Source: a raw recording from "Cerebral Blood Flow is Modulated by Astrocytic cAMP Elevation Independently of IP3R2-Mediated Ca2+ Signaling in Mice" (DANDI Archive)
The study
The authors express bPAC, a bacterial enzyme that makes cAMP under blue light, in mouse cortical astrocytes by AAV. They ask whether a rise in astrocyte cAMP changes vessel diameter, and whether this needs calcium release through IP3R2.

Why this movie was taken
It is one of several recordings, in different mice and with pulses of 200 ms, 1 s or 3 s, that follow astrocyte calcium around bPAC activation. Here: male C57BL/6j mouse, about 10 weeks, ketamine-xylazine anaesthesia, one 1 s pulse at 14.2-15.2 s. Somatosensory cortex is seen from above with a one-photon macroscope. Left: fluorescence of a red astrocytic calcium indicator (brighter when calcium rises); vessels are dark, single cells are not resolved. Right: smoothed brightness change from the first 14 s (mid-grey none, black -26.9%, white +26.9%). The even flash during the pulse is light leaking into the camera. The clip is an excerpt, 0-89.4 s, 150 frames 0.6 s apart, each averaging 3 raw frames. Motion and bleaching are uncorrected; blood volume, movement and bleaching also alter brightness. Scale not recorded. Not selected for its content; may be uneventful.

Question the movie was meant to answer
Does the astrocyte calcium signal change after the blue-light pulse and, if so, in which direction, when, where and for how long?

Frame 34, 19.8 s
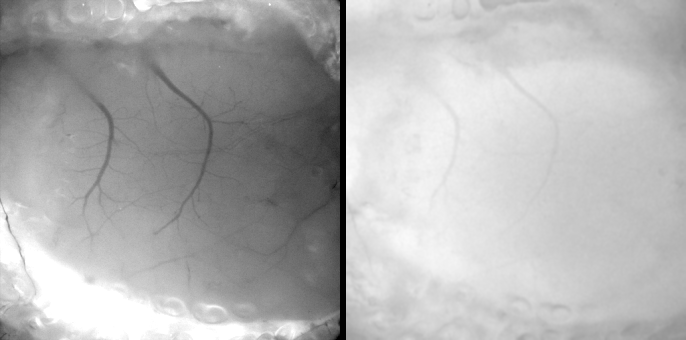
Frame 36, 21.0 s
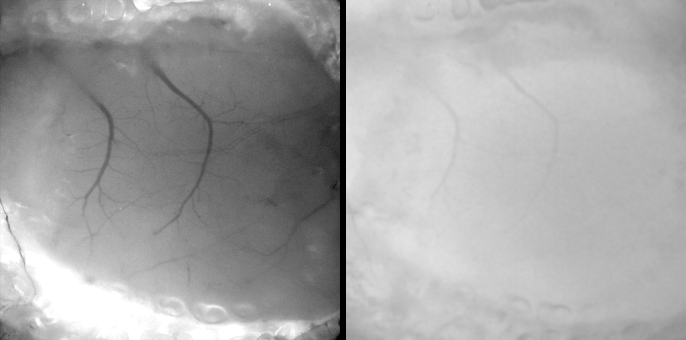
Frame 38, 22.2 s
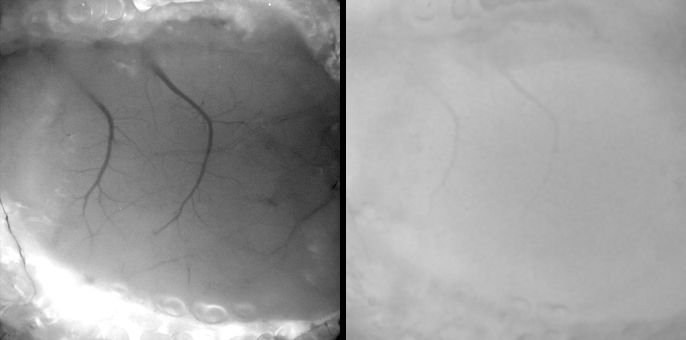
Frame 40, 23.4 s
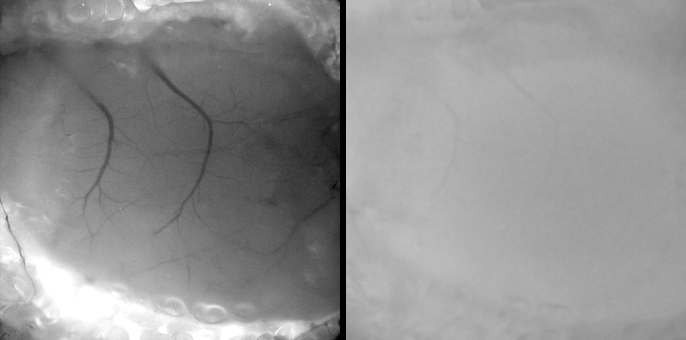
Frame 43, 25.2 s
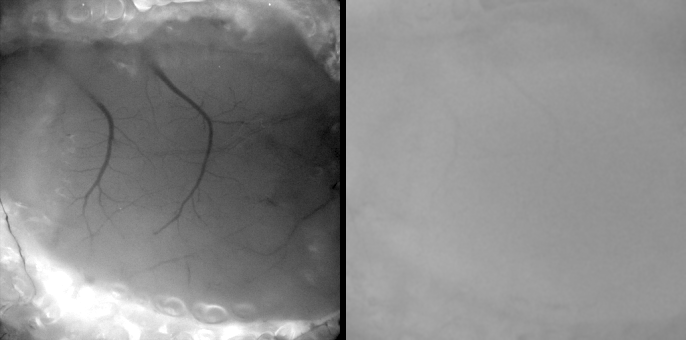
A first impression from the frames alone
One fine crossing vessel stays dark in the change map after the calcium peak, while the trunks' contrast fades. In the close-ups from 19.8 to 23.4 s, and faintly at 25.2 to 30.6 s, a thin crossing line remains darker than its surround. Meanwhile both trunks fade in step with the tissue. Weaker calcium gain over a vessel should fade with the tissue, so the excess suggests extra absorption, as from a small delayed arteriole dilation. It appears after the calcium peak and is gone by about 33-39 s. That order would suit astrocyte calcium acting on a feeding arteriole, but calibre cannot be measured here and the line is near noise.

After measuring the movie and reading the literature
One artery stays dark after a light pulse
In one of three recordings of the same artery, a fluctuating surface vessel stayed dark, probably widened, until about 31 s after the recording began (16 s after a blue-light pulse that raises astrocyte cAMP), while the veins faded with the calcium signal; the cause is untested.

First, what is missing: the same artery shows no such event in either of two other recordings of this mouse, its diameter was not resolved, and there is no light control without the enzyme. Everything below rests on one event in one of three recordings.

The thin crossing line is real. It is a branching tree, darker at 24-31 s than 300 random placements of its middle path, with drift within 0.04 px. The trunks fade roughly in step with tissue; the tree's relative contrast grows. My first excess figures used frames where the change panel clips over left-hand vessels. Repeated on unclipped frames, 5 of 5 tree segments keep excess darkness and 0 of 9 other small vessels do. The fluorescence panel alone agrees (r=0.99), so panel scaling and smoothing are not the cause.

The vessel behaves like an arteriole: broad, shallow, double-edged, crossing trunks that look like veins, and fluctuating alone among the vessels. The event's cross-profile resembles that of its spontaneous swings. The simplest reading is that it stayed near its dilated state until about 31 s. Vessel absorption is known to dim fluorescence. During 20.4-31 s its rhythm fell to venule noise, below all 82 outside windows, but that window was chosen after seeing the event.

Chance remains serious. The 12-s mean is about twice as deep as any outside window. With a larger, venule-like tissue coefficient this margin vanishes (-0.143 against -0.145), although surrogates still give p=0.011. The start moves from 16 to 24 s with the same choice, so the order 'calcium, then dilation' is not shown.

A second fluctuating segment in the same mouse darkened after the 200 ms pulse in 30118, but brightened in 30117. That is mixed support. Other mice could not be tested: the search failed on the known tree.

The cause is open. Blue light alone dilates surface arterioles, not veins, under this anaesthetic (the nearest paper). Light-activated astrocytes or light-made astrocyte cAMP raise cortical flow. Calcium as actuator is disfavoured by the source title, by Gq experiments and by larger calcium rises in the siblings, though chemogenetic calcium has accompanied transient dilation. The source paper could not be opened, but its theme is vessel change after astrocyte cAMP.

I rate this a real vessel event, slightly more likely evoked than chance, and a new case of a known kind. What would be new is the interruption of vasomotion, which needs repeats.

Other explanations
1. Chance long spontaneous dip: about 30%. For: ongoing swings, non-repetition, loss of exceptional depth at 1.5%. Against: 12-s means about twice any outside window at the lower coefficient.
2. Direct photodilation: about 35% of the evoked case. For: blue light dilates surface arterioles, not veins, under ketamine-xylazine without opsins. Open: fluence unknown, no control.
3. Astrocyte cAMP on the arteriole: about 45% of the evoked case. For: source title; DdPAC raises cortical flow. Against: siblings.
4. Astrocyte calcium as actuator: about 10% of the evoked case. Against: source title; no dilation with Gq-driven calcium; larger calcium peaks in siblings (+61%, +43%) without the line. For: a chemogenetic calcium rise was accompanied by transient dilation.
5. Slower loss of perivascular indicator signal, calcium falling differently beside this artery: about 10%. A weaker constant gain is rejected by the rising ratio; a differential decay cannot be excluded, but does not predict the match to the spontaneous profile.
6. Motion, focus, sensor row, display: under 5%. Tree is oblique and branched, drift 0.04 px, both panels agree.

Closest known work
Nearest: PMC5290324 (opened). Blue light dilates surface arterioles and not veins under ketamine-xylazine without opsin. Same: vessel selectivity, anaesthetic, light. Differs: fibre light, measured diameter, no bPAC. Left as new: only a sustained hold with damped rhythm, seen once in a calcium channel.
PMC12554215 (opened): red-light DdPAC in astrocytes raises cortical flow; mesoscale, no single arteriole in passages read.
PMC4468581 (opened): ChR2 astrocytes, flow onset 0.7 s, vasodilation; cation channel, laser speckle.
PMC10487464 (opened): Gq-driven astrocyte calcium did not dilate arterioles.
PMC9780254 (opened): chemogenetic astrocyte calcium rise accompanied by transient dilation.
PMC12119086 (opened): vessel dilation dims fluorescence by absorption.
PMC12096159 (opened): arteriolar vasomotion near 0.1 Hz is ordinary.

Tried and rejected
Motion; random-line noise; circular path choice; right-panel smoothing, 8-bit steps or clipping as the source (left panel r=0.99, unclipped ratio); constant tissue scaling; pure sideways shift. Resting width does not explain the siblings (FWHM 5 px in all three). Delayed onset: not established. Search for the same in other mice: method failed its positive control. Three-frame averaging could alias breathing or heartbeat into the apparent rhythm, so its frequency is not interpreted; it would not readily produce an 11-s plateau. Tests that could not be run: diameter, opsin-free light control, repeated pulses.

